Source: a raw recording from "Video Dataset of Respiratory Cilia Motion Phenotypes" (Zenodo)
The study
The authors filmed mouse trachea samples under different temperatures, drugs and ACE2 manipulations, to build a benchmark set of videos for computer analysis of cilia motion. At least three ciliated edges per sample were filmed; this is one of 14 control fields. The file name suggests the first of two preparations, 22 C, field 2 (inferred). The number of mice is unknown.

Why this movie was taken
It is a control recording with no stimulus during the clip, and was not chosen for any event. A live tracheal piece from a BALB/c mouse (6-10 weeks), in L-15 medium with 10% FBS, was imaged within 2 days of collection at 22 C, with the ciliated edge seen from the side. Single panel, label-free DIC in grey, one focal plane; no fluorescent marker. 0.0998 µm per pixel, field 64 µm wide. 125 frames, 8 ms apart, 0 to 0.992 s, the whole deposited clip, cut from a 6 s recording; timing rests on the stated 250 frames/s. Each frame averages two raw frames, which blurs fast motion; camera stripes were subtracted and there is no registration. Small motionless dark specks are probably dust in the optics, and faint lines camera pattern. The direction of the larynx is unknown.

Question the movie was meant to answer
What motion, if any, occurs along the ciliated edge of untreated trachea at room temperature, where, and with what timing?

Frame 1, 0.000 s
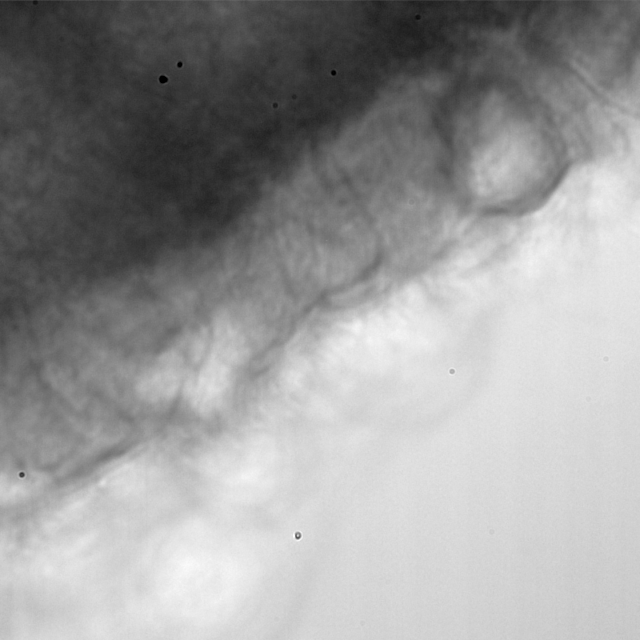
The tissue is living airway lining seen edge-on, with its apical surface facing the culture medium that now fills the lumen. Mouse tracheal epithelium mixes multiciliated cells with secretory, mostly club, cells, and basal cells lie beneath them. Each multiciliated cell carries a few hundred motile cilia, several micrometres long. In these cilia, ATP-driven dynein arms slide the nine outer microtubule doublets, and because the sliding is restrained it becomes bending. A fast effective stroke and a slower recovery stroke, staggered between neighbours, normally carry mucus toward the larynx. Cooling slows dynein, so beating at 22 C should be slower than at body temperature. This unstimulated control asks which stretches of the edge beat, and how fast.

The epithelium still holds together here: a paler band of cells with faint lateral borders lines the dense, light-absorbing tissue, and a dark apical contour bounds it. Fine, slanted streaks just beyond the middle of that contour are probably cilia, while the softer haze farther out could be out-of-focus cilia, mucus or shed material. One rounded cell or vacuole, about 12 µm across, bulges toward the lumen; it may be a secretory dome or a cell swelling after dissection. A single frame cannot tell beating from resting cilia.

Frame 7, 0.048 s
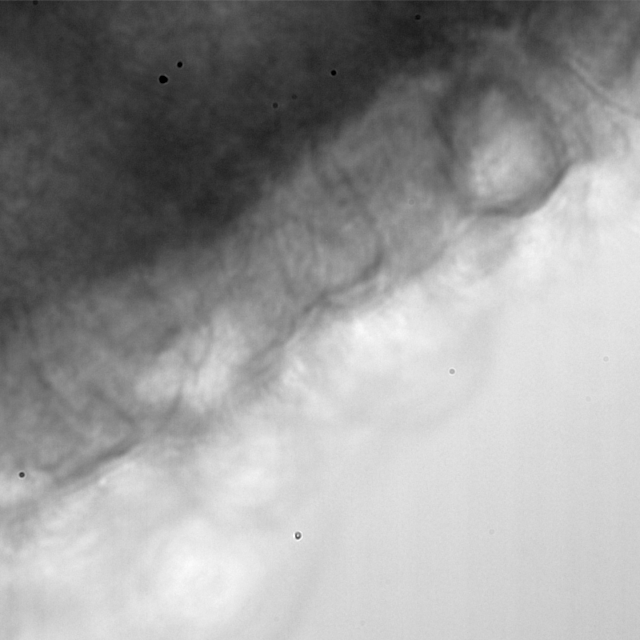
Cilia along the middle of the edge are beating, which settles what the first frame could not. Within 48 ms the fine streaks just outside the apical contour change slant and regroup from frame to frame, while the cell borders behind them and the rounded cell hold still, so the movement belongs to the cilia and not to drift of the tissue. The fringe between this stretch and the rounded cell also changes, darkening in patches, so more than one cell's cilia are probably active. The contour farthest from the rounded cell holds still, but the fringe outside its end changes about as much as the fringe next to the rounded cell, so beating cilia may lie there too.

The fringe has not clearly returned to its starting pattern, so this is probably only part of a stroke cycle. That is expected: in mouse trachea at 22 to 24 C, cilia beat at about 12.6 Hz, or 80 ms per cycle, in similar medium (PMC4199259). Overlapping cilia and frame averaging hide single shafts, so effective and recovery strokes cannot yet be told apart.

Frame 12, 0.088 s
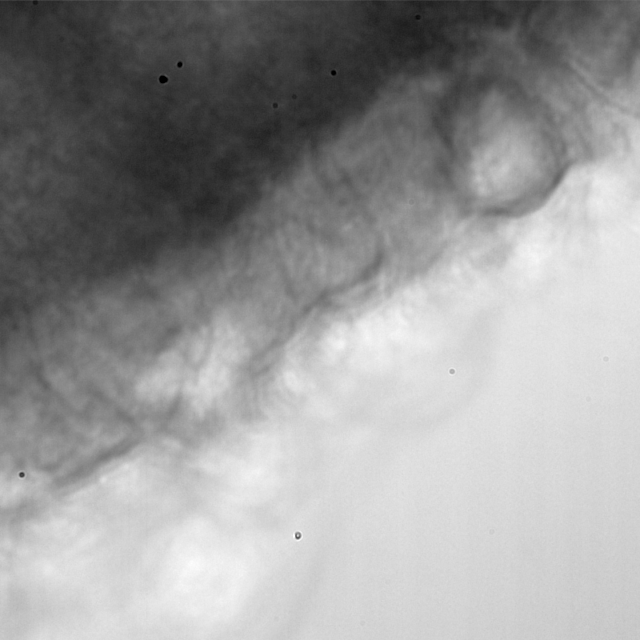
Cilia beside the pale patch of the epithelium swing in one direction along the edge, so we now see part of a stroke and not just flicker. Their shafts first lean toward the side of the rounded cell, come closer together around 0.064 to 0.072 s, and by 0.088 s stand as a row of slightly curved streaks leaning the opposite way. The cell borders behind them stay put, so the axonemes are bending, probably as dyneins on one side of each axoneme dominate. Neighbouring shafts end up nearly parallel, which suggests they are close in phase, perhaps through coupling by the fluid between them.

The sweep takes most of the 40 ms and the shafts have not swung back, which still fits a cycle of about 100 ms or more. It could be either stroke, since one pass gives no speed to compare. Cilia nearer the rounded cell also rearrange, and the haze beyond the far contour shifts, so that stretch may carry beating cilia out of focus.

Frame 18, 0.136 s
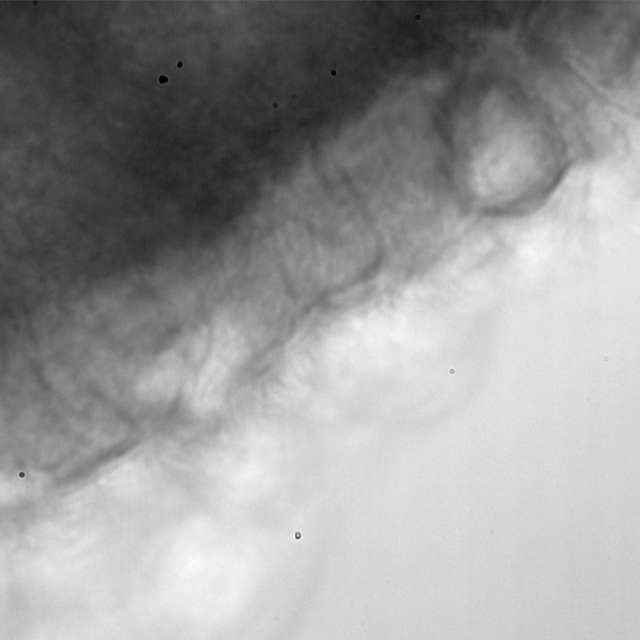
The cilia beside the pale patch are now reversing, so dyneins on the opposite side of each axoneme have probably taken over the sliding. The shafts keep much of their far-leaning, curved pose through about 0.096 s. They then regroup, and by 0.128 to 0.136 s they form a comb of short, nearly parallel streaks standing closer to perpendicular to the apical surface, partway back toward the rounded cell. The cell borders stay put.

The return is gradual, spread over roughly 30 to 40 ms, and looks unfinished. The arrangement at 0.136 s resembles that near 0.032 s, so one cycle may take about 104 ms, although one match is weak evidence. The two directions do not differ enough in speed to name the effective stroke.

The fringe between the pale patch and the farther contour also gains dark, streaky texture by 0.136 s, and the one next to the rounded cell thins from a broad dark patch to a narrow streak. Cilia there are probably beating too, although their phase relative to the middle stretch is unclear.

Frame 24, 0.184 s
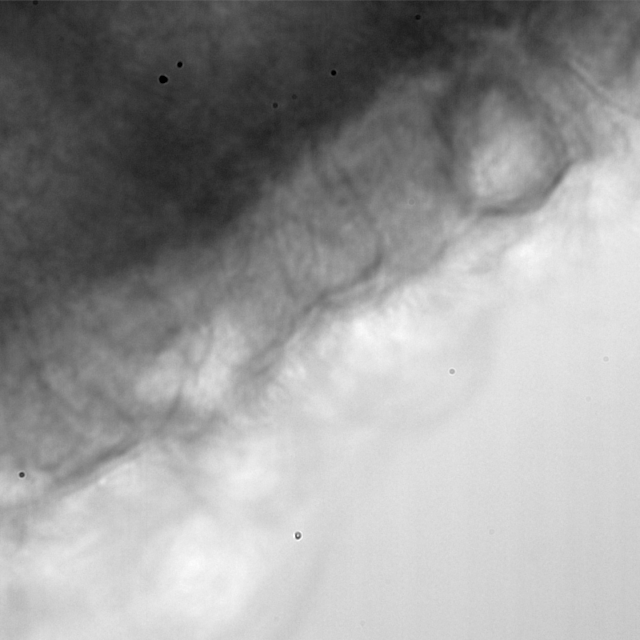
Cilia of the middle stretch have probably started a second stroke cycle. Their shafts draw together into a darker, less resolved bundle beside the pale patch around 0.152 to 0.160 s, then separate again by 0.168 to 0.184 s into a row of short, slightly curved streaks. This resembles the run-up to the first sweep, near 0.05 to 0.08 s, so one cycle probably takes roughly 100 ms, about 10 Hz. Farther toward the rounded cell, the cilia at 0.184 s have returned closely to their arrangement of 0.056 s, a cycle of about 128 ms or 8 Hz. Neighbouring groups may therefore differ in beat frequency, and the two strokes still cannot be named.

Activity also reaches the far end of the edge. Dark, streaky texture grows outside the end of the far contour from about 0.160 s, as it did near 0.03 s, while curved streaks appear and shift where that contour meets the pale patch. The contour itself stays put, so poorly focused cilia are probably beating there, though moving mucus could contribute. These regions change at different moments, suggesting their cells are not all in phase.

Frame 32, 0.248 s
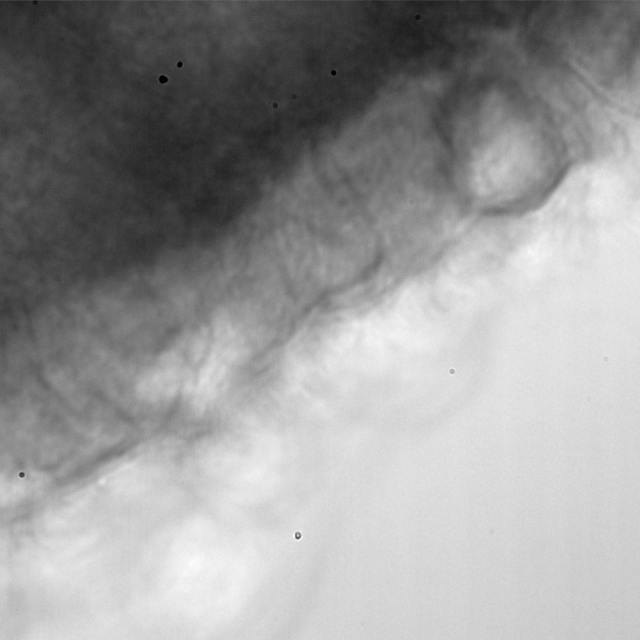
Cilia keep cycling along the edge, and neighbouring stretches now look clearly out of step. Beside the pale patch, the far-leaning row of shafts returns near 0.200 s, regroups by 0.208 to 0.216 s into a comb of short, curved streaks, and then spreads into longer, fainter streaks by 0.224 to 0.248 s. The far-leaning row last stood there at about 0.096 s, so the cycle takes about 104 ms, or 9.6 Hz.

Toward the rounded cell, dark streaks appear at 0.240 s lying almost flat against the apical contour and persist at 0.248 s, while the contour itself stays put. These are probably cilia bent low, as in the recovery stroke, when airway cilia typically sweep close to the cell surface; an end-of-stroke pose is also possible. The arrangement here resembles that of about 120 to 130 ms earlier, so these cilia probably beat nearer 8 Hz than their neighbours' 9.6 Hz. Closer to the rounded cell, curved shafts emerge by 0.248 s. Groups beating at different rates drift in and out of step, so no single metachronal wave could stay locked across them.

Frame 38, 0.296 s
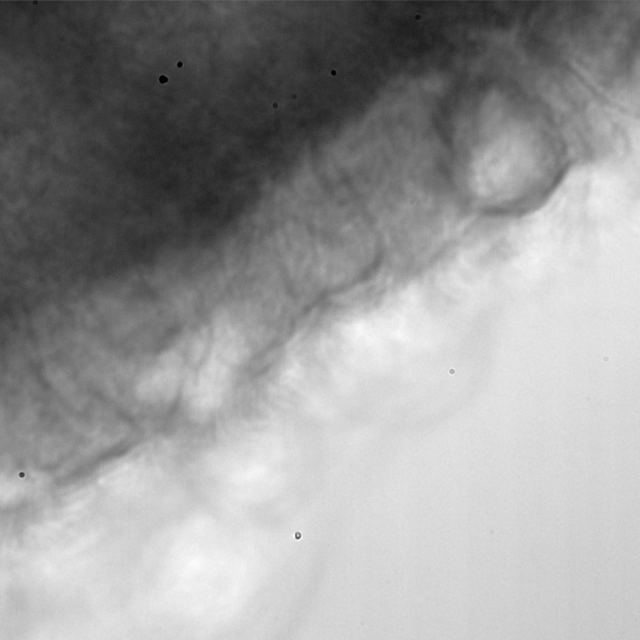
Cilia beside the pale patch are keeping a fairly regular beat, which suggests that their dyneins are switching sides on a steady cycle. The long, faint shafts become clearer as a leaning fan around 0.264 to 0.280 s, then gather by 0.288 to 0.296 s into a dark bundle that is becoming the far-leaning row. Similar poses came near 0.088 to 0.096 s and 0.192 to 0.200 s, so two successive cycles each took about 104 ms, or 9.6 Hz, with 8 ms sampling and overlapping cilia leaving an error of about half a hertz.

Toward the rounded cell, the low-lying streaks do not persist: they break up within about 10 to 20 ms, and short, more upright shafts show there by 0.288 s. This supports a passing stroke pose rather than stuck cilia or mucus, but not specifically the recovery stroke. The fringe next to the rounded cell darkens into a broad patch by 0.296 s, like the one that began near 0.02 s. If that is one cycle, these cilia take about 270 ms, less than 4 Hz, and are much slower than their neighbours.

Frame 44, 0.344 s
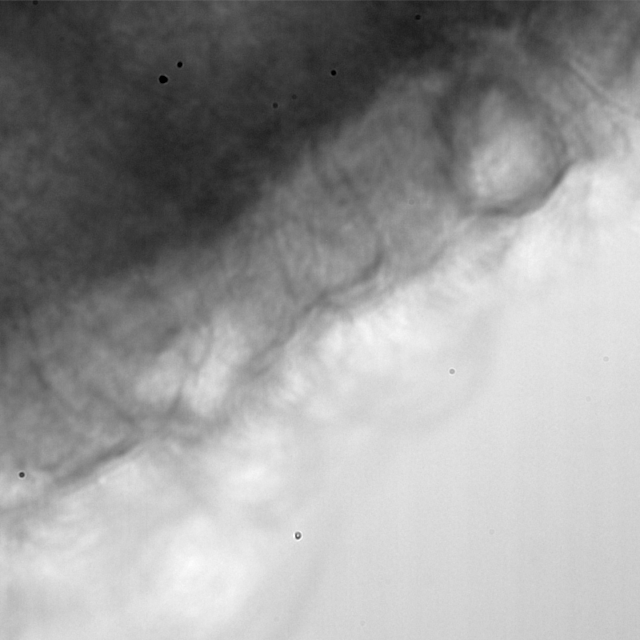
Cilia beside the pale patch swing back from their far-leaning pose, probably as dyneins on the opposite side of each axoneme take control of the bend. Around 0.304 s their shafts form the dark far-leaning row; by 0.328 s they are short, curved, well-separated streaks standing more upright, and by 0.344 s they spread into a longer, fainter fringe. This repeats the reversal seen at 0.096 to 0.136 s and again about 104 ms after that, so the rhythm of about 9.6 Hz holds for a third cycle.

Where the apical contour passes below the pale patch, curved streaks lying nearly along the surface emerge from about 0.320 s and persist to 0.344 s, so cilia there are probably bent low while their neighbours stand up. A similar arrangement stood there near 0.160 s, which suggests a cycle of about 180 ms, or 5.5 Hz. Toward the rounded cell, a short dark hook of cilia lies near the contour at 0.344 s, just as it did at 0.216 s, about 128 ms earlier. That stretch therefore keeps its own beat near 8 Hz.

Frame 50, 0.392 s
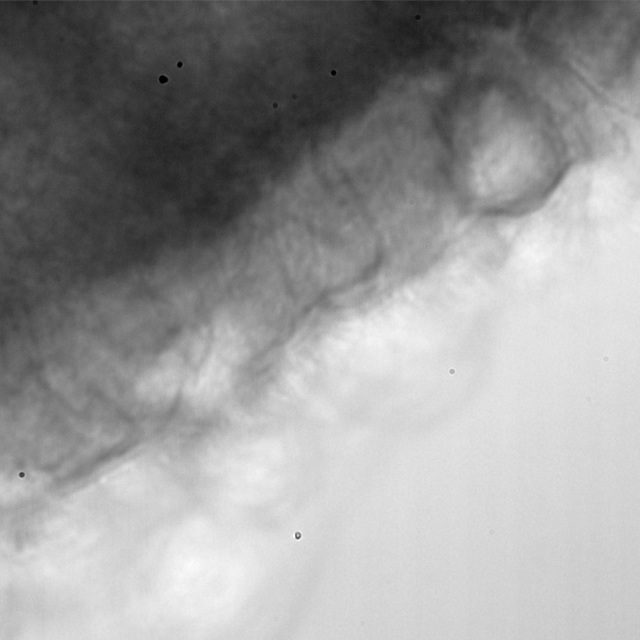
Cilia at the far end of the edge come into view as shafts, which strengthens the case that this stretch beats and is not just stirred by moving mucus. At 0.344 to 0.360 s, faint curved bands lie outside the end of the far contour. By 0.368 to 0.384 s, several nearly parallel dark streaks stand beside them and persist to 0.392 s, while the contour stays put. These are probably bundled cilia swinging into a more visible pose. Similar streaks stood there at about 0.200 to 0.232 s, so one cycle takes roughly 170 to 180 ms, slower than 6 Hz.

Beside the pale patch, cilia gather again into a dark bundle by 0.384 to 0.392 s, about 104 ms after the bundle at 0.280 to 0.288 s, so the faster rhythm there continues. Toward the rounded cell, the dark hook has given way to short, fine shafts, so that pose was again transient. Neighbouring stretches remain out of step, with no wave running across them.

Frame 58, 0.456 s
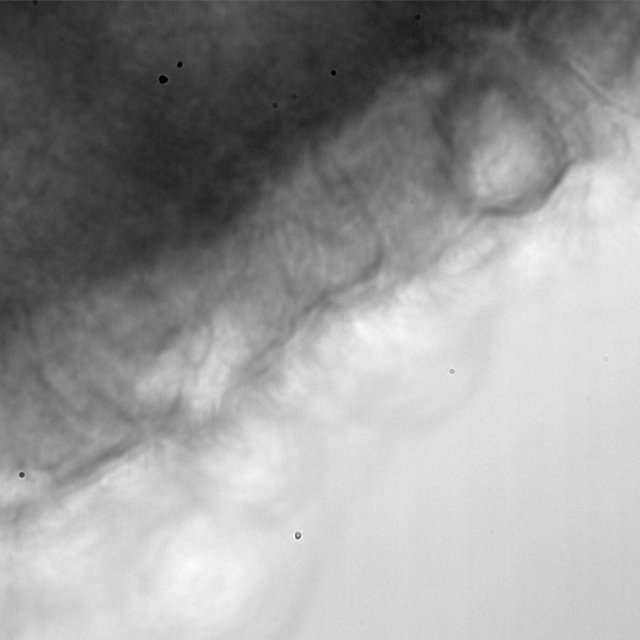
Cilia where the apical contour passes below the pale patch rise from a low bend to a more upright pose, probably as dynein activity shifts to the opposite side of each axoneme. Curved streaks have lain low there, with some change of shape, since about 0.320 s; they last until about 0.416 s and fade by 0.424 s. By 0.448 to 0.456 s, short shafts stand nearly perpendicular below the patch and beside the inner end of the far contour, while the cell borders hold still. Similar upright shafts stood there near 0.288 s, so the cycle is roughly 170 ms, about 6 Hz, much slower than the cilia just beside the patch.

At the far end, the streaks seen at 0.392 s fade, and fainter ones are present by 0.456 s, consistent with continued beating there.

Toward the rounded cell, the cilia at 0.456 s resemble their arrangement at about 0.320 s, roughly 136 ms earlier, so they still beat at close to 7.5 Hz. Next to the rounded cell, a narrow dark streak stands at 0.440 to 0.460 s, as near 0.150 s, so its cilia keep the slow beat of nearly 300 ms.

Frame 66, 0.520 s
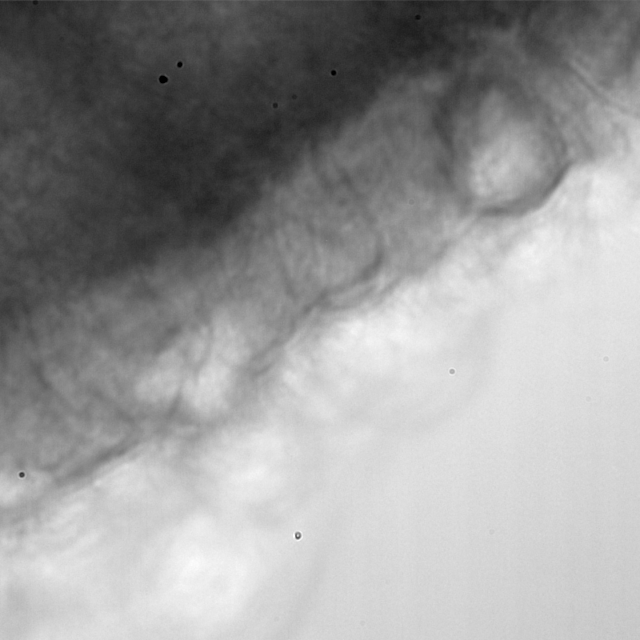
Cilia where the apical contour passes below the pale patch bend low again, so their dyneins are probably still alternating sides on a steady cycle. Short, upright shafts persist there to about 0.464 s; by 0.496 s curved streaks slant outward, and by 0.512 to 0.520 s they lie nearly along the surface. The previous low phase set in near 0.320 s, so the onsets are about 180 to 190 ms apart, between 5 and 6 Hz. Beside the pale patch, a fan of separated, curved shafts stands out at 0.480 to 0.488 s, then blurs as its neighbours flatten. These two stretches beat at different rates, so their phase relation keeps changing.

Toward the rounded cell, short shafts are visible around 0.480 s, but streaks lie low against the contour again by 0.512 to 0.520 s. This low pose came only about 65 ms after the last dark streaks there, yet the stretch as a whole repeats its arrangement after about 136 ms. Low streaks therefore appear more than once per cycle, or in cilia of different phase, and a single low pose is a poor timer.

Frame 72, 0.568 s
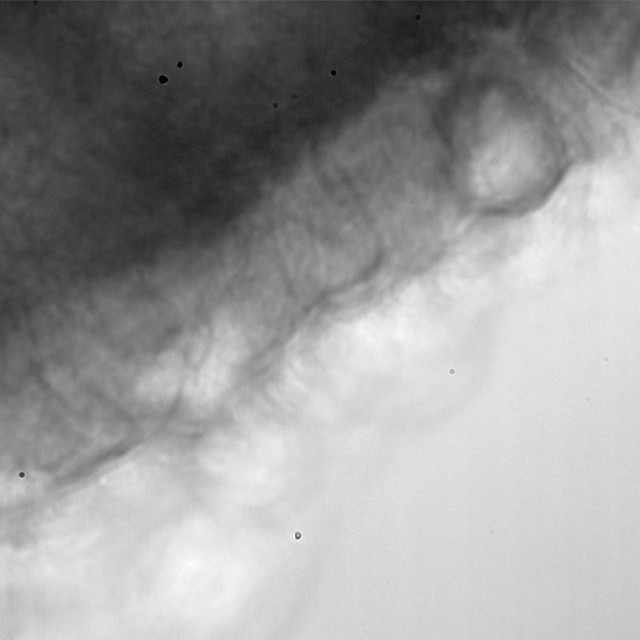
Cilia at the far end of the edge pass through another visible stroke pose, so their dyneins are probably cycling steadily, though at a slower rate than those beside the pale patch. Several short, nearly parallel shafts stand outside the end of the far contour at 0.520 to 0.536 s, then merge into a soft dark patch by 0.544 to 0.568 s. The equivalent dark shafts and patch stood there at 0.368 to 0.400 s, so the spacing is roughly 160 to 175 ms, about 6 Hz.

Beside the pale patch, the far-leaning row returns near 0.528 s, and fine, curved shafts fan out by 0.568 s much as they did near 0.456 s, about 110 ms earlier. Just below the patch, the low streaks soften around 0.536 to 0.544 s, but a flat streak darkens again by 0.560 to 0.568 s. That is too soon for a second cycle; the flat streak resembles the low arrangement near 0.384 s, about 184 ms before, so it is probably the later part of one long low phase.

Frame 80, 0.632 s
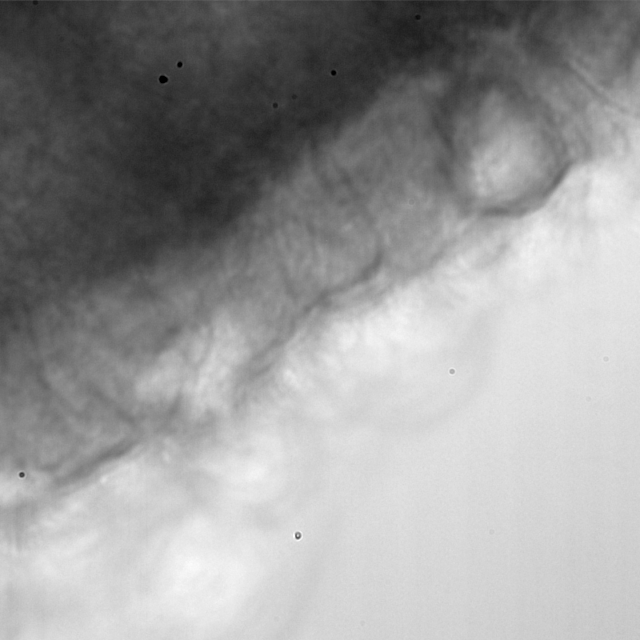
Cilia just below the pale patch swing from a low bend to a more upright pose, so dynein activity has probably shifted across each axoneme again. A flat streak lies along the surface until about 0.576 s, breaks up by 0.592 s, and by 0.624 to 0.632 s gives way to short shafts nearly perpendicular to it, while the cell borders hold still. Similar upright shafts stood there near 0.448 to 0.456 s, so one cycle takes about 176 ms, between 5 and 6 Hz; no upright pose was clear in between.

At the far end, nearly parallel shafts reappear by 0.592 to 0.600 s and streaks darken there again by 0.632 s. Both fall within one slow cycle, since the arrangement at 0.632 s resembles that near 0.472 s, so both stroke directions may show shafts, or cilia of different phase overlap. The fringe next to the rounded cell also darkens into a broad patch, from about 0.560 to 0.590 s. Its last broad patch formed near 0.290 s, so these cilia again take close to 290 ms per cycle, about 3.5 Hz.

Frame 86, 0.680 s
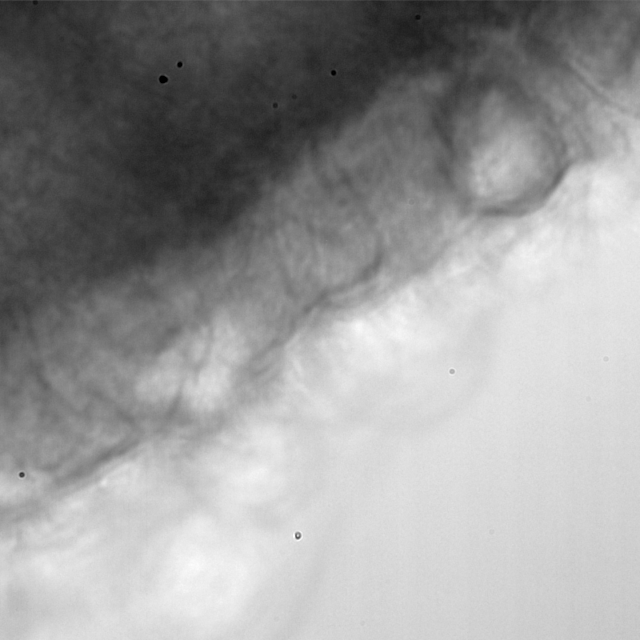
Cilia just below the pale patch complete the other half of their swing, probably because sliding has passed to dyneins on the opposite side of each axoneme. The short upright shafts of 0.632 s are replaced from about 0.656 s by streaks lying nearly along the surface, still low at 0.680 s. The arrangement at 0.680 s resembles that at 0.496 s, when the previous low phase was setting in, so the cycle is again about 184 ms. At the far end, the upright dark streaks also give way to a flatter band beside the contour, as near 0.504 s, suggesting that cilia there bend low too, with a cycle of about 176 ms.

Next to the rounded cell, the dark patch persists until about 0.656 s, then disperses within 8 to 16 ms into fine slanted shafts and a paler fringe, while the cell itself stays put. Beating cilia probably cause this: overlapping shafts would darken the fringe until they separate. The patch lasted roughly 70 to 90 ms and vanished faster, but this contrast change is not shaft speed, so the effective stroke remains unnamed.

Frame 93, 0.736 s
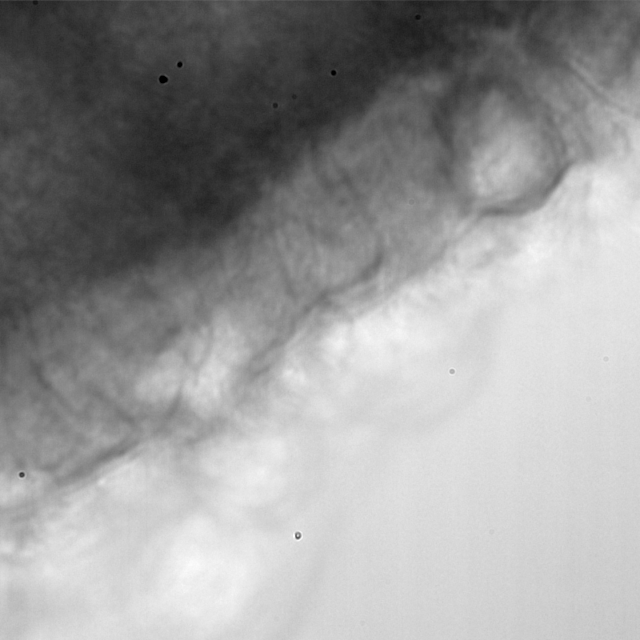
Cilia at the far end of the edge show most of a stroke, probably as dynein activity passes from one side of each axoneme to the other. The flat band they formed at 0.680 s separates into fine, curved shafts by 0.688 to 0.696 s. Short, nearly upright shafts stand there at 0.704 s, darken into an overlapping clump by 0.720 s, and slant back along the surface by 0.736 s, while the contour stays put. Upright shafts also stood there near 0.376 and 0.536 s, so each cycle takes about 160 to 170 ms, close to 6 Hz.

Beside the pale patch, separated shafts form the far-leaning row by 0.712 to 0.720 s, about 104 ms after the last one near 0.616 s, and merge into a blurred, patchy fringe by 0.728 to 0.736 s. Next to the rounded cell, a dark streak returns by 0.728 to 0.736 s, but it is narrow, unlike the broad patch that formed near 0.560 to 0.590 s. A narrow streak last stood there at 0.440 to 0.460 s, about 290 ms before, so these cilia probably pass through two different dark poses in each slow cycle.

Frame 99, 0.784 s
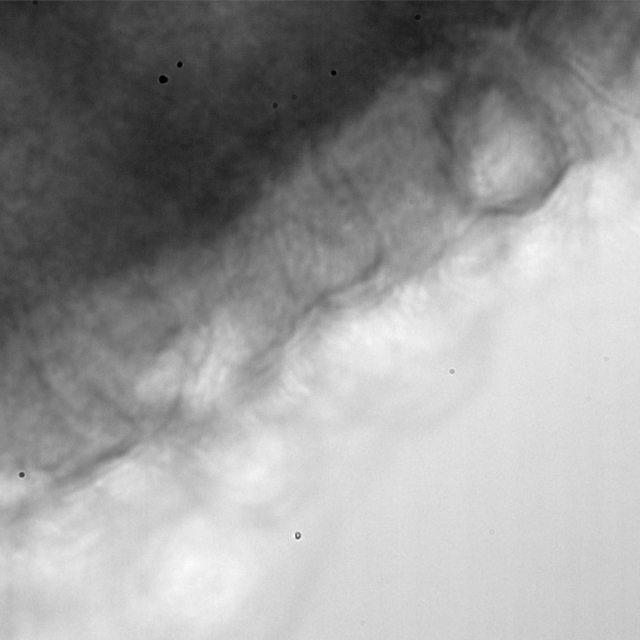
Cilia at the far end of the edge complete another swing into a low pose, probably because sliding has again passed to dyneins on the opposite side of each axoneme. Their slanted streaks gather into a more upright dark clump around 0.744 to 0.760 s, which fades, and by 0.784 s a flatter band continues the line of the contour. A flat band also stood there at 0.680 s, but the cilia around it are arranged differently. The whole pattern instead resembles that near 0.600 s, about 184 ms earlier, so this end still beats at between 5 and 6 Hz.

Beside the pale patch, the blurred fringe resolves into a comb of fine, separated, slanted shafts by 0.784 s. The same arrangement stood there near 0.584 s, two cycles of about 100 ms before, so the middle stretch keeps its rhythm. Fine slanted shafts also emerge toward the rounded cell, while the dark streak beside that cell persists and thickens, so its slower cilia remain out of step.

